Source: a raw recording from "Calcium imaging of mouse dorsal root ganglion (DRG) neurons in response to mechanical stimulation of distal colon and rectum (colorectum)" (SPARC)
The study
The authors record calcium signals from mouse dorsal root ganglion (DRG) neurons while stimulating the attached distal colon and rectum (colorectum) mechanically and chemically, to characterize the sensory neurons serving it and locate them in thoracolumbar and lumbosacral ganglia.

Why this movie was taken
It is one of many recordings of whole ganglia; nobody chose it for what it shows, and it may be uneventful. It shows the L2 DRG of mouse 20201008 (saline group), ex vivo and still connected to the colorectum. VGLUT2 sensory neurons express GCaMP6f (brighter when calcium rises); widefield. Only a small share of the neurons serve the colon. Stimulus, from the file name: graded distension, steps from 15 to 60 mmHg; onset times not recorded. Left: fluorescence, reduced in size. Right: same field, aligned, each spot's rise over its baseline relative to its surroundings (black none, white 6%), lightly smoothed in space and time. The right panel hides field-wide changes; focus shifts, movement or debris can light it up, and rings or crescents during shifts are probably dust. There are 175 frames, one in 7 of 1225, so brief events can be missed. No time stamps; complete recordings of this series last about 30 to 35 s. Scale not recorded.

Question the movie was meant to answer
Do any neurons in this ganglion change their calcium signal during colorectal distension, and if so which, when and how strongly?

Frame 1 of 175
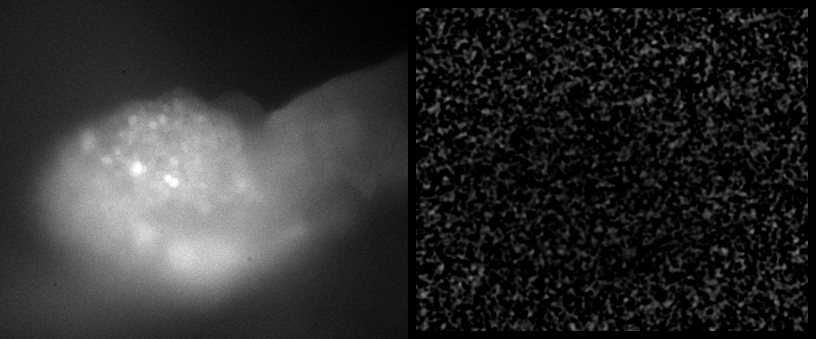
The L2 ganglion houses the cell bodies of sensory neurons whose peripheral axons reach skin, muscle and viscera and whose central axons enter the spinal cord. Few, if any, serve the colorectum: splanchnic colonic somata are placed at T10 to L1 and pelvic ones at L6 to S1 [PMC6288476], and tracing from the mouse distal colon labels mainly L6, with fewer cells in S1 and T13 to L1 [PMC11263295]. When distension stretches the gut wall, mechanosensitive endings depolarize and fire; as spikes reach the soma, voltage-gated calcium channels open, and GCaMP6f in the VGLUT2 neurons brightens within a fraction of a second, then fades more slowly as calcium is cleared. Stepping pressure from 15 to 60 mmHg probes which neurons respond and at what threshold, since in other work some colonic afferents respond at low pressures and others only near the noxious range.

The ganglion now looks quiet. Rounded somata are resolved in a cluster near its upper surface, while deeper or out-of-focus neurons merge into a diffuse glow, and a nerve trunk or root leaves on one side. Two or three somata are much brighter than their neighbours, which could mean more GCaMP, higher resting calcium or poor health; brightness alone does not show firing, and their centres are saturated here, so a further rise would be hard to see. The relative-change map has only fine speckle spread across tissue and empty bath alike, so no soma stands out as active yet.

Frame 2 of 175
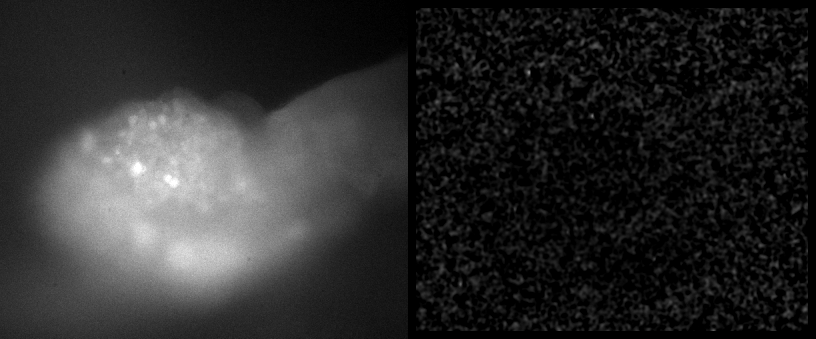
The sensory neurons remain at rest over this interval, a fraction of a second if the recording ran the usual length. No soma in the resolved cluster brightens, and the two or three brightest cells hold their level, so their brightness still looks like a standing property rather than a burst of firing. The relative-change map has become dimmer everywhere, in the empty bath as well as over the ganglion, so this is less noise and not neurons falling silent.

A few pinpoints stand out in the map, but at least two match dark specks in the bath beyond the ganglion edge. The one over the upper part of the ganglion is smaller than a soma and matches no visible brightening, so I would not count it as a calcium response. Either distension has not begun, or it has not yet driven any visible neuron enough to raise its somatic calcium detectably.

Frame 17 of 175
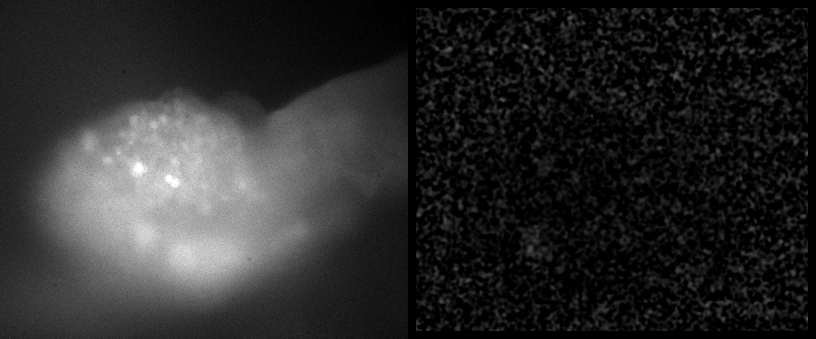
The ganglion is being pulled slightly sideways, and a small part of it may be starting to respond, though too weakly to call firing. From about frame 8 (roughly 1.5 s if the recording has its usual length) the tissue slides by about a tenth of a bright soma's width and stays there. The ganglion shifts at the same frames in other distension recordings of this series, but not in a recording of mucosal flow. This is therefore probably the first pressure step, around 15 mmHg, tugging on the attached nerve.

Most resolved somata hold their level. From about frame 13 a faint patch develops in the relative-change map over the deeper, blurred tissue, beside one of the diffuse bright spots, and it strengthens to the current frame. It is broader than a focused soma, with a rise of well under 1%, as expected if an out-of-focus neuron's calcium climbs and its light is spread by the overlying tissue. A second, fainter rise sits over or beside the brightest soma, too close to the noise to count. Because the tissue has just moved, a small change in focus could brighten both places without any calcium entry; a neuronal signal should keep rising or decay smoothly.

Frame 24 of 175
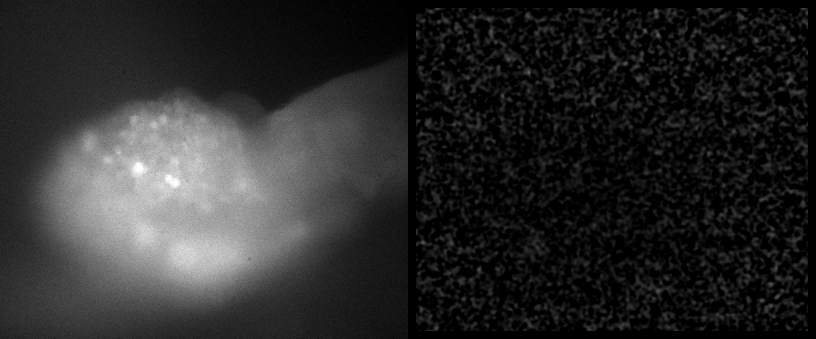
The possible responder in the deeper tissue is subsiding instead of building. Its patch is clearest at the start of this interval, at about 0.7%, and has lost roughly half its strength by the current frame, a decline of about 1 s if the recording has its usual length. Calcium clearance after a brief burst could produce that: pumps and exchangers lower somatic calcium, GCaMP6f releases it, and the blurred glow fades.

The ganglion stays in its shifted position throughout, so the first pressure step is probably still held. The patch therefore fades without the sideways movement reversing, which makes that movement alone a poor explanation, although a separate change in focus could still do it. If the patch is a neuron, it adapted within a second or two of steady stretch. The fainter rise by the brightest soma disappears over roughly the same period and I would drop it. The resolved somata hold their level, so no sustained response to a held pressure is visible.

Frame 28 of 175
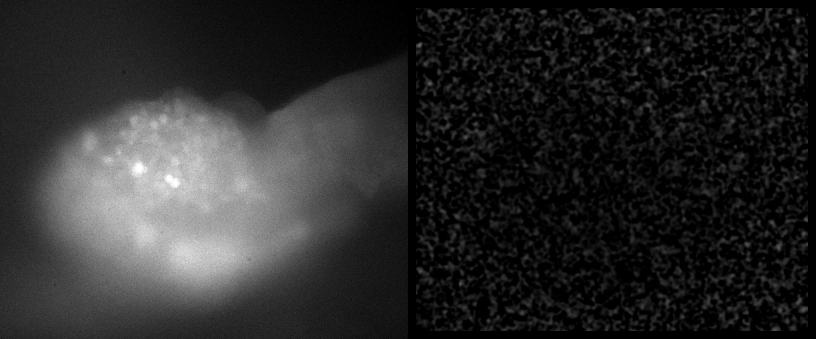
The visible neurons stay at rest through this interval, about 0.8 s if the recording has its usual length. No resolved soma brightens, the brightest cells keep their level, and the relative-change map holds only speckle. The weak patch in the deeper tissue sinks into the noise within the first few frames.

The ganglion is still held in its shifted position, so the gut is probably still at the first pressure. If the deep patch was a neuron, it fired a brief burst near the start of the stretch and then adapted. That would be less odd for a splanchnic fibre than for a pelvic one: splanchnic stretch-sensitive afferents adapt faster to held distension, and mesenteric ones often adapt rapidly, although those usually need noxious pressure [PMC6288476]. A passing focus change remains plausible. The silence elsewhere suggests that this pressure is below threshold, or that no colonic neuron lies in the visible layer.

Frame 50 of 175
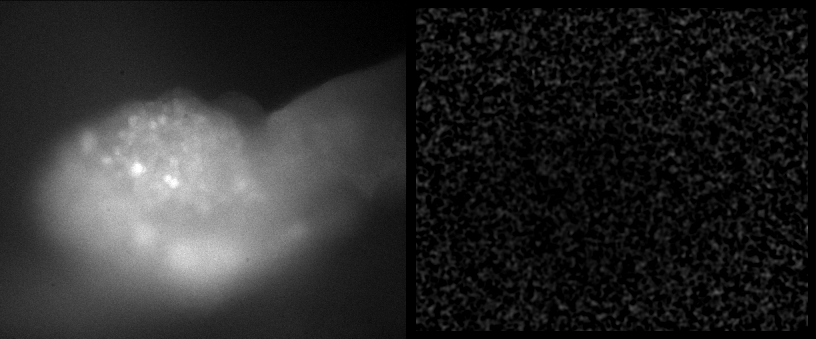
The visible L2 neurons remain quiet while the gut is probably released and stretched again. The ganglion slides back at about frame 32, rests for about 1.5 to 2 s, then shifts in the same direction at about frame 41, slightly further than before, and stays there to the end of the interval. The dark specks do not travel with it, so the tissue itself moves. A held pull that ends and returns stronger fits the end of the first pressure step and the start of a second, probably near 30 mmHg, transmitted along the nerve.

No resolved soma brightens at the release or at the new pull, the brightest cells hold their level, and the map shows only short-lived speckle. The deeper candidate does not return, although the pull is now larger. A distension-driven neuron should respond at least as well to the higher pressure, so it was more probably a spontaneous burst or a focus change, unless it had not recovered from the first stretch. The speckle is weakest over the bright ganglion, so a lasting rise of a few per cent in a focused soma should have shown; a few spikes, or activity in a deep neuron, could still be missed.

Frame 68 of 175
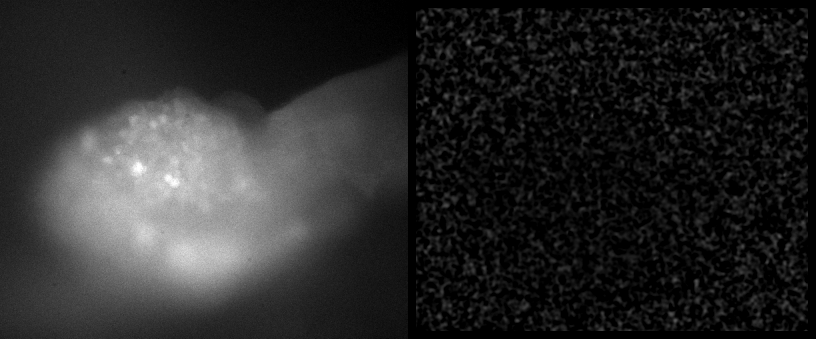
The visible L2 neurons stay quiet through the rest of what is probably the second pressure step and through its release. The ganglion keeps its shifted position until about frame 64, having been held for about 24 frames, or 4 to 5 s if the recording has its usual length, then slides back. Published recordings from a similar preparation used 5 s steps [PMC6513768], which fits. Every resolved soma holds its level during the hold and at the release, and the map shows only speckle that settles on no cell. The nerve trunk looks equally unchanged, though calcium signals in its axons would be hard to detect at this magnification.

The lack of fluctuation also argues against strong ongoing bursting in the resolved cells. In other work only about 3 to 4% of DRG neurons fire spontaneously in vitro or under deep anaesthesia [PMC6625980], so a later evoked rise should be easy to recognise. The deeper candidate has still not recurred. Two probable pressure steps have now recruited no clear responder in this layer, which is unsurprising where so few cells serve the colon.

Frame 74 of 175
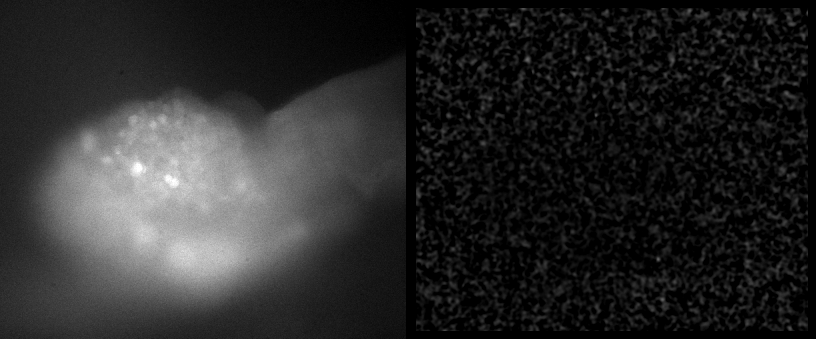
The visible L2 neurons stay at rest for about another second, if the recording has its usual length. The ganglion lies in its unpulled position until about frame 72, then begins to shift again in the same direction, probably as a third pressure step begins. No resolved soma brightens, the brightest cells keep their level, and neither the deeper tissue nor the nerve trunk develops a patch that lasts. The pinpoints that appear with the shift fall on dark specks, in the bath and over the lower ganglion, so they are dust that the tissue slides past rather than neurons.

The quiet means that no new, sustained recruitment is detectable here, but the new stretch has lasted only a few tenths of a second, too little to judge. It does not show that the colonic afferents are silent: a few spikes in a deep soma, or firing in axons whose cell bodies lie in another ganglion, would leave this view unchanged.

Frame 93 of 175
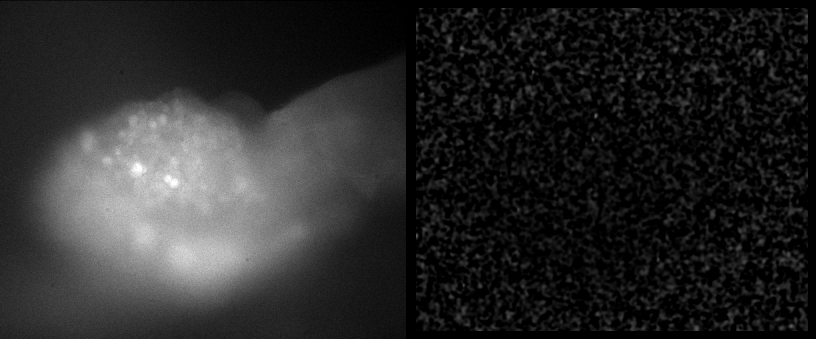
The visible L2 neurons remain quiet for roughly another 3 to 4 s, if the recording has its usual length, although the gut is probably at its third pressure, near 45 mmHg. The ganglion reaches a larger shift than before, by about an eighth of a bright soma's width, and holds it. No resolved soma makes an abrupt rise, and nothing persists over the deeper tissue or nerve trunk. The pinpoints in the relative-change map are smaller than somata; those in the bath, over the lower ganglion and near the top of the soma cluster all fall on dark specks, so none is evidence of calcium entry.

The recording is now just past its midpoint. At a pressure that is already noxious for mice, the silence makes a stretch-sensitive colonic neuron in this focal layer unlikely. It is not excluded, because splanchnic afferents adapt faster than pelvic ones [PMC6288476] and a short burst in a deep cell could be missed. Afferents that need still higher pressure could be recruited later.

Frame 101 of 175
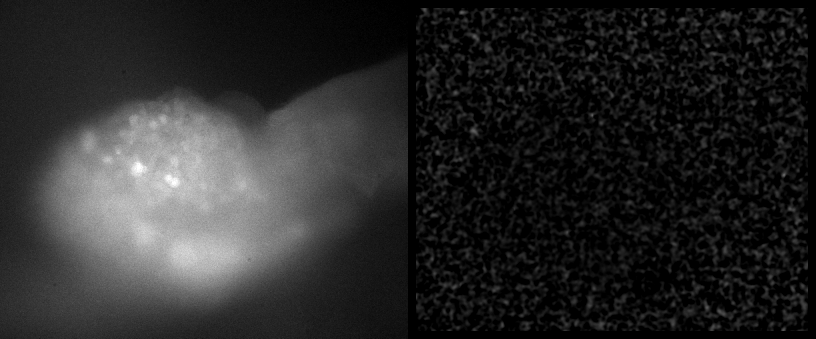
The visible L2 neurons stay at rest as the gut is probably released again. The ganglion holds its shifted position until about frame 97 and then slides back within a few frames, so the third pull lasted about as long as the second, 4 to 5 s if the recording has its usual length. No resolved soma brightens or dims at the release, and no rise lasts from frame to frame over the soma cluster, the deeper tissue or the nerve trunk. One brief pinpoint in the relative-change map falls on the dark speck in the bath, and a faint spot at the end lies near the ganglion's edge without any soma brightening there, so neither is good evidence of calcium entry.

GCaMP6f signals usually outlast a burst by several hundred milliseconds, so strong firing in a focused soma should have spanned several of these frames even though only one in seven is shown. The silence is therefore unlikely to come from sampling alone, at least for sustained firing, but isolated spikes or deep neurons could go undetected.

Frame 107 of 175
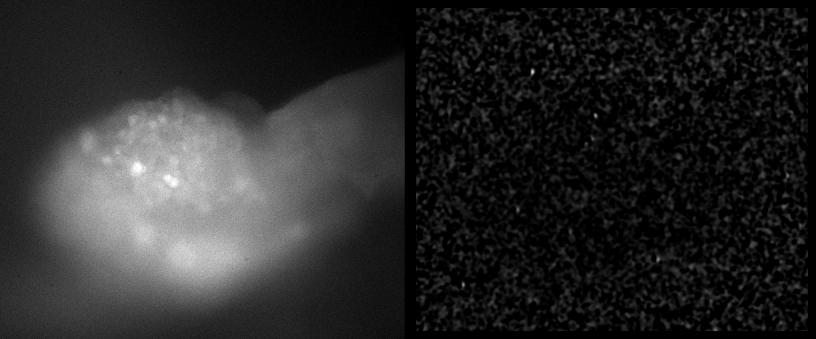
The visible L2 neurons stay at rest for about another second, if the recording has its usual length, while the strongest pull so far begins. At frame 106 the ganglion jumps sideways by about a fifth of a bright soma's width. That fits the onset of the last pressure step, near 60 mmHg, with the distending gut tugging harder on the attached nerve. Each resolved soma, including the brightest, holds its level, and neither the deeper tissue nor the nerve trunk develops a rise that lasts.

Several pinpoints appear together in the relative-change map as the tissue moves. They match dark specks in the bath, over the lower ganglion and near the top of the soma cluster. Simultaneous, sub-soma points across bath and tissue fit fixed dust that the ganglion slides past, not calcium entry.

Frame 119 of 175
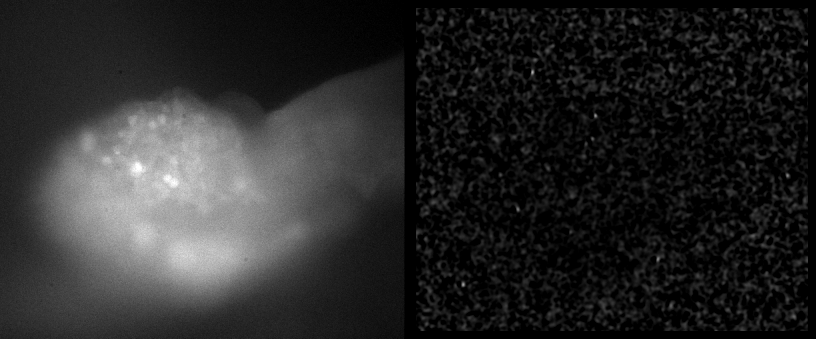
The visible L2 neurons show no clear response for about another 2 s, if the recording has its usual length, although the gut is probably held at its highest pressure. The ganglion stays at its largest shift throughout. The resolved somata, including the brightest ones, show no abrupt rise, and neither the deeper tissue nor the nerve trunk develops a lasting one. A faint smudge beside the bright pair of somata in the last frame is no stronger than the speckle, so it would have to persist or grow before it suggested calcium entry.

The sub-soma pinpoints recur at the same places throughout, including those on the dark specks and one toward the far end of the nerve trunk. Persistence alone does not make them neuronal: the ganglion is being held away from its resting position relative to fixed dust. A held displacement fits a sustained pull on the nerve better than vibration or slow drift, and shows that the stimulus probably reaches the tissue mechanically even though no soma here clearly answers it with calcium.

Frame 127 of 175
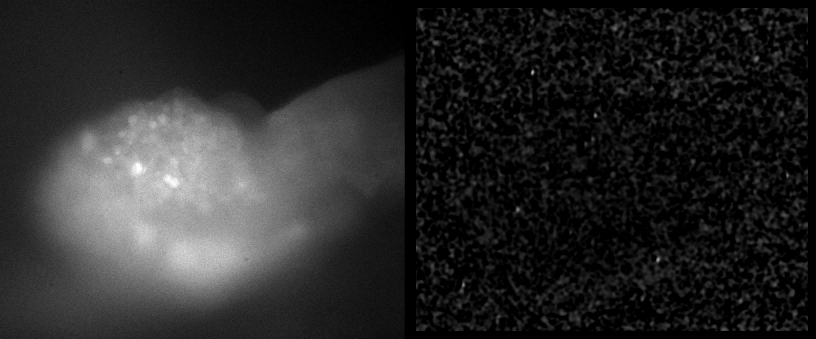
Two small neighbouring cells on the flank of the resolved cluster, near the brightest soma, now stand slightly above their surroundings. They are clearest together around frame 123 and lie roughly 1 to 1.5% above their early level relative to the surrounding tissue. No brightening can be seen by eye, because the whole preparation is slowly dimming. The pull on the ganglion is still held, so a response to the highest pressure is possible. However, the rise is far smaller and slower than the abrupt transients of at least 3% used elsewhere to score colonic neurons [PMC6513768], and unequal bleaching or a slow change of focus could also produce it. The faint smudge beside the bright pair does not persist.

The sub-soma pinpoints stay fixed over bath, ganglion and nerve trunk alike, as expected for dust. In the last two frames a faint, broad haze appears along the ganglion's lower margin, near the dark speck. It follows the edge of the tissue instead of forming a soma-sized patch, so the pull deforming that margin is likelier than neurons firing, although deep, blurred cells cannot be excluded.

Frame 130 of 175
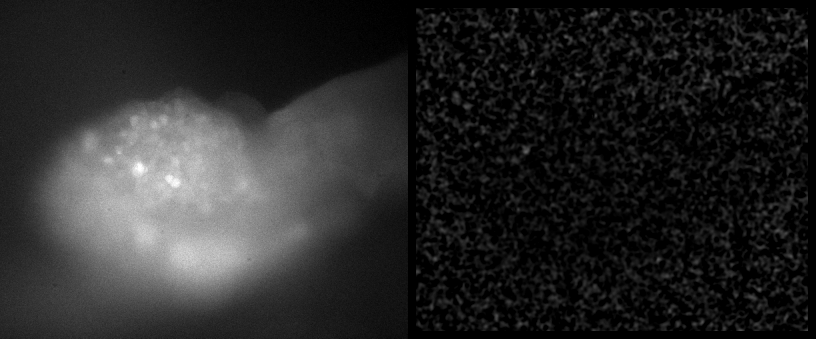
The ganglion begins to spring back toward its resting position at frames 129 to 130, so the highest pressure is probably being released, after a hold of 4 to 5 s if the recording has its usual length. The small cell on the flank of the resolved cluster keeps its slight rise of about 1.5 to 2% relative to the surrounding tissue, and its patch is prominent at frames 129 and 130. It remains as the dust pinpoints fade, so it does not come from the sideways displacement itself.

A second cell just below it, also near the brightest soma, begins to brighten by about 1% over these frames. Its coincidence with the sudden movement leaves two readings: a brief response as the stretch ends, or a momentary change in focus or alignment. The other resolved somata hold their level. The fading of the pinpoints and of the haze along the lower margin supports movement, not neuronal activity, as the cause of both.

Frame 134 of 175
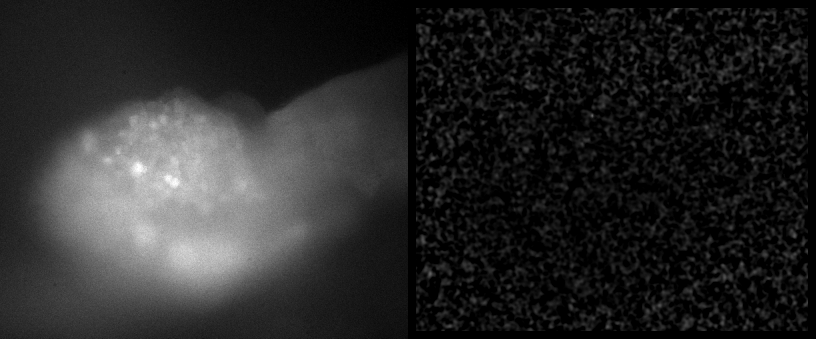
The flank cell's slight calcium-like rise persists after the pull on the nerve has gone. Its patch weakens after frame 131 but stays about 1% above the early level relative to the surrounding tissue, although in single frames it is hard to separate from speckle. A colonic afferent driven by stretch would be expected to fall back quickly at release, so persistence counts against distension as the direct cause, as well as against displacement.

The second cell below it behaves differently: its rise peaks at about 2% near frames 131 to 132 and has faded by the current frame, having lasted less than about a second and a half if the recording has its usual length. A few spikes could produce so small and short a GCaMP6f signal, but it coincides with the ganglion settling back, so a transient misalignment explains it at least as well. The other resolved somata hold their level, and nothing persists over the deeper tissue or nerve trunk. The pinpoint near the top of the cluster lies on a dark speck.

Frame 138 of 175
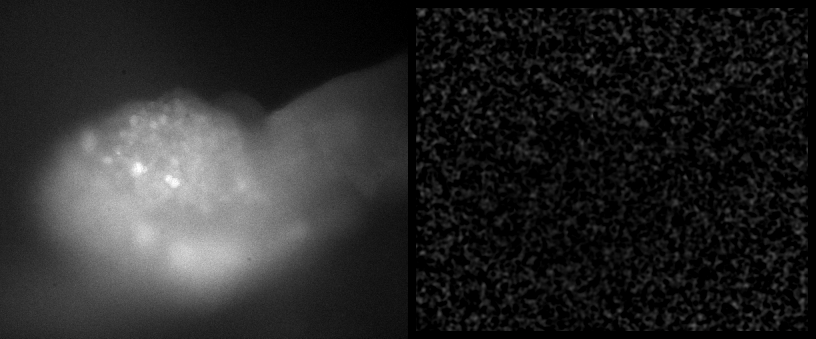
The visible L2 neurons stay at rest for about another 0.8 s, if the recording has its usual length. The ganglion lies near its original position, so the gut is probably no longer distended. The resolved somata, including the brightest ones, hold their level, and nothing lasting emerges over the deeper tissue or nerve trunk.

The exception is still the small flank cell near the brightest soma, which keeps a rise of roughly 1% relative to its surroundings. In any one frame this is no stronger than blotches elsewhere, but it stays at the same cell from frame to frame, which noise would not. A slow change that outlasts the stimulus could be a maintained calcium elevation, slower bleaching than its neighbours or a gradual change of focus; nothing here separates these. The pinpoint near the top of the cluster stays fixed on a dark speck and never spreads to the size of a soma.

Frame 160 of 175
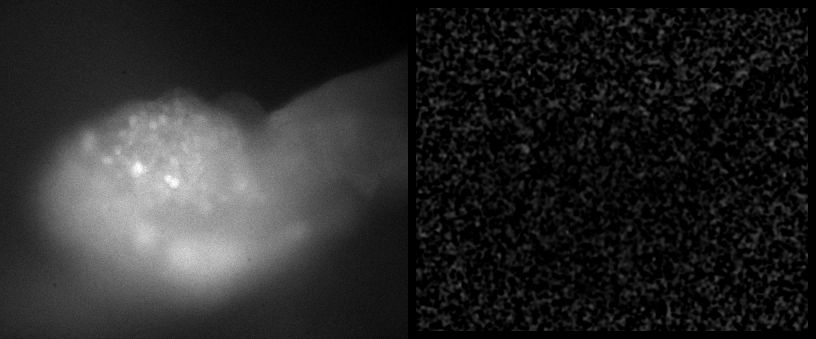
The small flank neuron near the brightest soma climbs further, although the ganglion now lies still and the gut is probably no longer distended. Its patch in the relative-change map is distinct by frame 149 and clearest at frames 153 to 156, when the cell stands about 2% above its early level relative to the surrounding tissue, and it is only a little weaker by frame 160. The neighbour just above it rises alongside, to about 1.5%. The change looks like a gradual ramp with small fluctuations, not a burst that is cleared in about 2 s.

Firing driven by gut stretch would not be expected to keep growing with the stretch gone. Slow calcium accumulation, spontaneous activity or after-discharge could do it. So could bleaching that is slower in these two cells than around them, or a local change of focus, since neither cell brightens in absolute terms while the preparation dims. Sideways misalignment is now unlikely, because the tissue is steady. The other resolved somata hold their level.

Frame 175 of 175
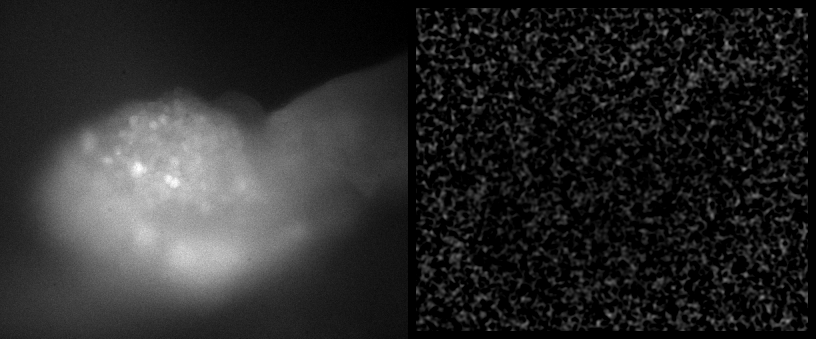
The small flank neuron holds its slight rise to the end instead of clearing it. It stays about 1.5 to 2% above its early level relative to the surrounding tissue through frame 173, and its neighbour about 1.3%. Across the recording the flank cell loses only about 3% of its fluorescence while the ganglion loses about 6%, so the signal is a cell fading less than its surroundings, not one that visibly brightens. Slowly rising calcium could offset the fading, but slower bleaching or a gradual focus change would look the same. The apparent loss at frame 175 is uninformative, because noise rises over tissue and bath alike.

The other resolved somata dim together with the tissue and show no separate change. No neuron in the focused layer therefore shows a clear, strong response, and the slow rise in the flank pair does not follow the probable pressure steps, since it persists while the ganglion lies at rest. Weak firing, deep somata and colonic afferents housed in other ganglia would escape this view.

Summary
The L2 ganglion holds sensory neuron somata, few if any of which should serve the colorectum; colonic somata are placed mainly at T10 to L1 and L6 to S1 [PMC6288476]. Stretch of the gut wall opens mechanosensitive channels in the endings. If spikes reach the soma, calcium enters and GCaMP6f brightens, then fades as calcium is cleared.

The stimulus probably shows itself mechanically. The ganglion is displaced sideways four times, at about frames 8 to 31, 41 to 64, 73 to 97 and 106 to 129, each for about 24 frames (4 to 5 s if the recording has its usual length) and mostly further each time, and it returns in between. Other distension recordings of this series, from two mice and two spinal levels, move at the same frames; a mucosal-flow recording does not. These are very likely the 15 to 60 mmHg steps pulling on the nerve.

Nearly all resolved somata stayed level with their surroundings through all four, while the preparation dimmed by about 6%. A blurred patch in deeper tissue rose by about 0.7% at frames 13 to 26, peaking at 17 to 18, within the first step, and did not recur at the larger ones. Two small neighbouring cells on the flank of the cluster crept up relative to the tissue, detectable from about frame 120 and reaching about 2% and 1.5% by frames 153 to 157; they stayed up to the end, long after the last pull. A third cell beneath them rose briefly, to about 2%, around frames 128 to 134 as the last pull was released.

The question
No neuron in the focused layer gave a clear response to distension. If the displacements mark the pressure steps, the focused somata were silent at all four pressures; frames 50, 93 and 115 lie within steps two, three and four. The flank pair changes too slowly and persists after release, so it does not look driven by distension. The deep patch appeared only at the lowest step and could be spontaneous activity or a focus change. The third cell's brief rise could be a response to release, but coincides with movement. An L5 recording from the same mouse, prepared the same way, does contain unmistakable somatic rises, so strong responses can be seen by this method. Weak firing, deep somata, brief events between sampled frames and changes in the saturated brightest somata could be missed, so this does not prove that L2 lacks distension-sensitive neurons.

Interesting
1. The ganglion itself reports the stimulus: four held displacements with a common timetable across recordings. I am confident of the displacements and fairly confident that they are the pressure steps, with the order of pressures inferred from their growing size. Logging pressure alongside tissue position, or repeating with the nerve slackened, would test it.

2. The flank pair fades less than the tissue around it. Slow calcium accumulation, slower bleaching and a focus change all fit; confidence that it is neuronal activity is low. A calcium-insensitive co-expressed marker, recordings without stimulation and retrograde labelling from the colon would separate these.

3. Two or three somata stay far brighter than their neighbours without obvious fluctuation. The difference is certain, its cause is not: high GCaMP expression, raised resting calcium or damage are possible. A calcium-insensitive marker or lifetime calcium imaging, a viability dye, a depolarizing potassium challenge and a lower exposure to avoid saturation would help.

